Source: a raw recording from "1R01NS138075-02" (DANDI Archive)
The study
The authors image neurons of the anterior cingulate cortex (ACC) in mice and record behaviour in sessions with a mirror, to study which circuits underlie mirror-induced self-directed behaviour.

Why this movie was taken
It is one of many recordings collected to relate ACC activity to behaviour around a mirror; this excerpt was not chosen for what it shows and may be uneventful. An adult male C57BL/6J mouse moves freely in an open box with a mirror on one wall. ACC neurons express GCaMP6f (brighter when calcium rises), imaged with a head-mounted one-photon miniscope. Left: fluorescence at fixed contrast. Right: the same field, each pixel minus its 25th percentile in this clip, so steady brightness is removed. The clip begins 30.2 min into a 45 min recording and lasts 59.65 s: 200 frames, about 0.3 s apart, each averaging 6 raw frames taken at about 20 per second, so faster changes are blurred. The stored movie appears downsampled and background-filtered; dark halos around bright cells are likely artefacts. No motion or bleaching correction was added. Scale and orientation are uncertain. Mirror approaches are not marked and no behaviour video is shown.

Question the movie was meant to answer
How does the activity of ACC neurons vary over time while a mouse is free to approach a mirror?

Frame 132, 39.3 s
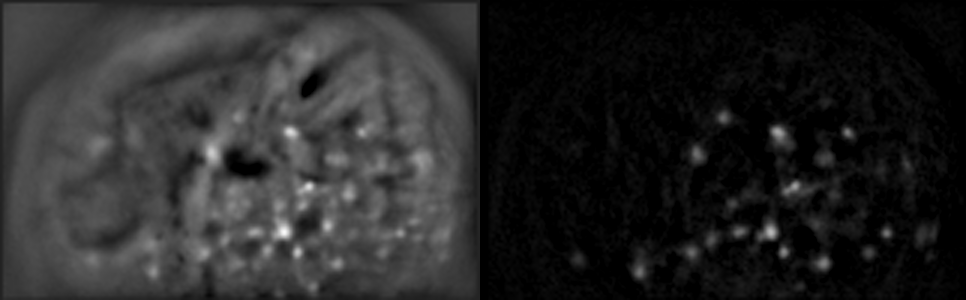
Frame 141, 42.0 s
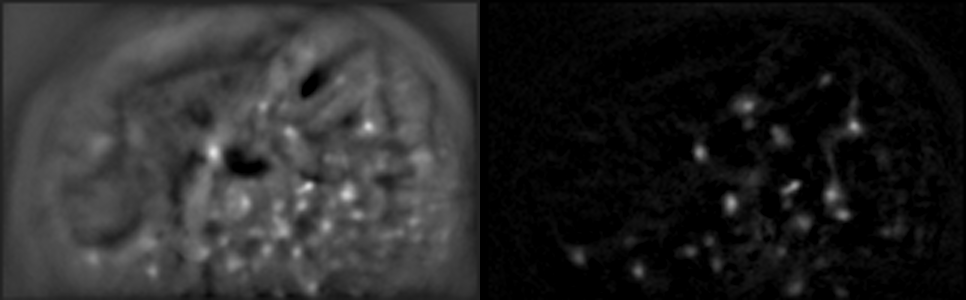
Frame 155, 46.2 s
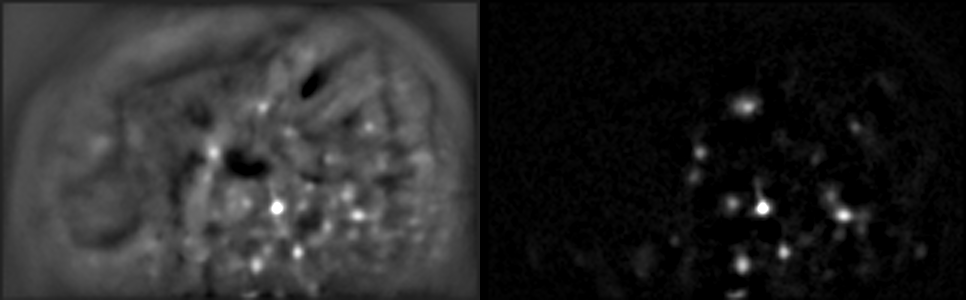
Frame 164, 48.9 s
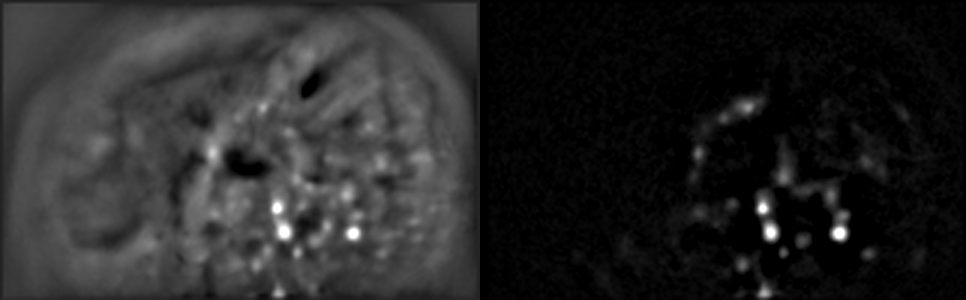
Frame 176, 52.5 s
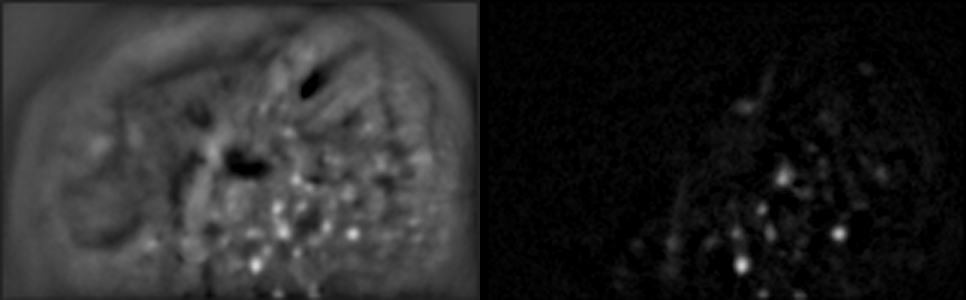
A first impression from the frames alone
One source stays raised for about 10 s, far longer than the typical transient. Seen: the source is clear by 42.0 s and is present in every sampled frame through 51.0 s (42.6, 44.1, 45.9, 46.2, 47.7, 48.9, 49.2 s). Only a faint remnant is left by 52.5 s. Over the same period most cluster cells rise, fade and are replaced. The notes mention this source only as one of several brightening 'across the gap'. It also looks broader than most somata. Established: the typical transient here takes about 1.4 s to halve, so a single burst would not last this long. Inference: it could be a tonically firing neuron, perhaps of a different class, two overlapping cells taking turns, or a slow non-spiking or glial signal if expression is not strictly neuronal. A state-coding plateau is possible, but behaviour is not shown.

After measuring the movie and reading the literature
Ten-second glow is mainly two overlapping bursts
A spot in a mouse's anterior cingulate cortex that seemed to stay lit for about ten seconds in fact flared twice, about four seconds apart, and the second flare began before the first had faded.

The first reader saw, in spaced stills, a spot across the dark gap that seemed to stay bright for ten seconds. The spot is real and is raised that long: it stays above a quarter of its maximum for 10.5 s, the longest such run of 56 sources. But it is not a plateau. Fluorescence peaks at 42.9 s, falls by nearly half by about 45 s, climbs to a higher peak at 47.1 s and then decays over several seconds. The sampled stills caught peaks and shoulders, so the trough passed for steady brightness.

The best reading is two main bursts from one source, summed by a slow indicator. At every decay tried, inferred input is several times stronger in the two bursts than between or after them, while a simulated plateau shows no trough. What remains open is whether the source is silent in between. Its main falls halve in 2.2-2.4 s, against 1.65 s after its own smaller event. With the faster value, 20% of the inferred input lies in the trough and tail, and a simulation with weak extra firing resembles the data. Slower decay after a strong burst would look the same.

Two neighbours taking turns would shift the footprint. Both bursts add the same shape (correlation 0.98), and a pair one pixel apart would have been detected; one half a pixel apart would not. The shape does drift in the tail, where a weak signal appears beside the core. It is too small to make either burst.

Long events are common: 11 to 15 sources in each of three other mice. Of 45 long runs in all four movies, 37 have two or more peaks, or 28 when peaks must be as distinct as about a quarter of maximum; at least 8 are single. Overlapping bursts are therefore a frequent form, not a rule.

Processing is an unlikely cause. Percentile subtraction cannot create the trough, because the unsubtracted panel shows it too; filtering makes a negative ring, not a lasting core. Averaging six frames hides faster structure within bursts, and a one-minute excerpt cannot say how often this cell does it.

No behaviour is marked, so nothing ties the bursts to the mirror; another cell with two bursts in this interval matches no better than chance. The record holds no results and I found no source paper. Summed transients are built into standard models. Neuronal identity and spiking are inferred. The finding is ordinary.

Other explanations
(1) Tonic plateau: expects no trough; simulated plateau ratio 1.00, data 0.55. About 2%; weak residual firing under the bursts is not excluded and is counted in the main explanation. (2) Two neurons taking turns: simulated pairs 1 px or more apart give shape correlation 0.92 or less and shift 0.45 px or more; the target gave 0.98 and 0.16 px (median for 93 other same-site pairs 0.95 and 0.30 px). A pair 0.5 px apart would give 0.98 and 0.23 px, so nearly stacked cells survive. Against constancy: correlation with the first peak drifts to 0.90 by 51-53 s and the centroid moves 0.5 px in x; the right flank (91,35) follows the core less well (r 0.87) than the left (0.99) and has its own bump near 48.6 s; the 31 s event correlates only 0.69. The largest late residual, 3.2 units at (92,31) against a late core of 12.3, lies beside the core, suggesting a weak neighbour or process in the tail, not a second cell making either burst. About 7%. (3) Glial or slow non-spiking signal: not testable without promoter or histology; 1-2 s rises, compact footprint and small fast events argue against. About 2%. (4) Motion, background or display artefact: left and right panels agree, motion at most 0.2 px, ring moves oppositely (r -0.89). About 1%. (5) State coding: needs behaviour, absent. The best-matched of 55 other sources, (119,71), also bursts twice (41.1 and 46.5 s; r 0.81), but the circular-shift null for the best match has 95th percentile 0.87 and derivative correlation is 0.38. No support.

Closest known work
Nearest opened: PMC5871355 (CNMF-E; passages read). Same modality, including prefrontal GCaMP6s data; it models each trace as spikes passed through an autoregressive rise and decay, so closely spaced bursts sum, and it treats overlapping cells. Differs in indicator; no passage I read concerned a ten-second event. PMC10942583 (passages read): mouse ACC, GCaMP6f miniscope with CNMF-E, social behaviour; passages read do not discuss event durations. PMC13748434 (passages read): ACC GCaMP6f miniscope; measures peak interval and decay area and notes such features mix burst probability, indicator kinetics and calcium handling; itch and pain, not mirrors. PMC5138832 (passages read): slow kinetics of high-affinity GCaMPs distort transients; cells and slices. What is left as new: nothing beyond this single instance.

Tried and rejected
Two-cell split: factorisation with 2-4 components, burst-by-burst footprints and a simulated control gave no split, though late frames show a weak neighbour. Shared state: did not beat the circular-shift null. Motion, saturation, display subtraction, background: nothing. My first statement that no input is needed in the trough or tail was narrowed: it holds only near a 2.5 s half-time. Not run: full-rate 20 Hz trace, the rest of the 45 min, behaviour alignment, promoter and histology; these data were not available.

